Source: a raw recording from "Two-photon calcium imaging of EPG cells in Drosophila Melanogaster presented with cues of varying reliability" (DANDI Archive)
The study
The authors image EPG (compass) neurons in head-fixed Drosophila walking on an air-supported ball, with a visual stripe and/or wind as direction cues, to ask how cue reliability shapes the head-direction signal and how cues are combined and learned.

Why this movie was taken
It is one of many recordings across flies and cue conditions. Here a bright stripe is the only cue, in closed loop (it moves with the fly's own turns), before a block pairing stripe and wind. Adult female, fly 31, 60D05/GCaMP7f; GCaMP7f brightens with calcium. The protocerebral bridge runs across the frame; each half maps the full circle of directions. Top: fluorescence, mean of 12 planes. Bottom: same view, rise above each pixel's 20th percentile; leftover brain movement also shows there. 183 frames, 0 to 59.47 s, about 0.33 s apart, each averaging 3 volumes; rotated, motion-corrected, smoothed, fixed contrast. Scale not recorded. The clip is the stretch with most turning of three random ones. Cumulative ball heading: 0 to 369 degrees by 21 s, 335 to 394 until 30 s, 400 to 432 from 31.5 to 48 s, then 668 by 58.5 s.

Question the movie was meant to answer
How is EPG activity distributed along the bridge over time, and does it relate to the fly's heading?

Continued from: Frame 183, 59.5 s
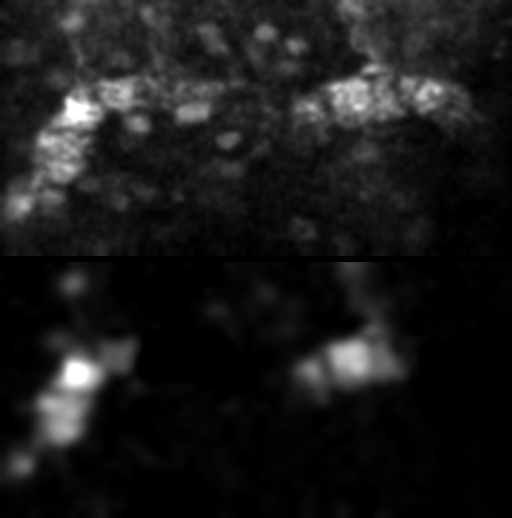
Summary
EPG neurons hold the fly's direction as one calcium bump on a ring, copied into each half of the bridge. Known recurrent excitation and broad inhibition sustain it, PEN neurons move it during turns, and visual input ties it to the stripe. Both copies shifted together throughout. From 0 to 21.9 s the bump moved back and forth between an outer and a medial site, often resting across the glomerulus in between (2.6, 8.5, 12.4 s). At 10.5 s activity briefly went flat and spread along nearly the whole bridge before re-forming medially. From 21.9 s the bump stayed mostly at the medial site, with excursions of a glomerulus or so near 28, 30 and 36.9 s, and held there from 37.3 to about 49.0 s while heading was nearly constant to 48 s. During the last large turn it crossed the in-between glomerulus at 49.7 s, reached the outer site by 50.3 s, advanced to 52.3 s, held while the fly stopped turning, and stepped on at 56.2 s as turning resumed. It recruited glomeruli that had been quiet, including one nearer the midline in the other half, then slipped back slightly and weakened by 59.5 s.

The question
Partly. EPG activity usually formed one peak per half. Many patterns that look divided in the first half are one bump centred on a glomerulus with a small calcium range; the patterns near 10.1 to 11.4 s are the best case for real division. The bump follows turning better than it follows absolute heading. Over 1.5 s steps its displacement correlates with the heading change (about 0.6 for the whole clip, 0.8 after 21 s, with steps roughly 0.8 of the turn). From 48 to 58.5 s it reproduces the fly's bursts and pause, moving roughly 160 to 190 degrees for 256 turned. But it also slips against turning, as from 3.0 to 4.9 s, 15 to 19.6 s and 30 to 31.5 s. Heading gained 369 degrees by 21 s, yet no frame shows a circuit of the bridge; the bump stayed within about 140 degrees. Another fly with the stripe as its only cue turned about 770 degrees in one recording, and its bump swept the bridge about twice, so a full circuit is visible when it occurs.

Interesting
1. The bump is moved by turns but keeps slipping back toward one side of the ring. The slips are clear, their cause is not. The stripe may pull the bump to a learned direction, a poorly anchored compass may drift, or the bump may under-integrate slow turns. Align bump position with stripe position at every frame, then jump the stripe in open loop to test how strongly it pulls.

2. The first half seems to favour two sites, but the glomerulus between them, like its counterpart in the other half, changes little in calcium signal. I am fairly sure this creates most of the apparent splitting and of the apparent broad and narrow states, and unsure whether it reflects expression, baseline or weaker drive. Image the ellipsoid body in the same fly, where every wedge can be compared, and see whether the bump passes smoothly.

3. The bump can move about 35 degrees in one frame with little sampled heading change (36.9 to 37.3 s). A brief out-and-back turn between heading samples or a true internal jump would look the same. Heading at imaging rate would decide; if the jumps remain, repeat while silencing PEN neurons, and separately Delta7 neurons.

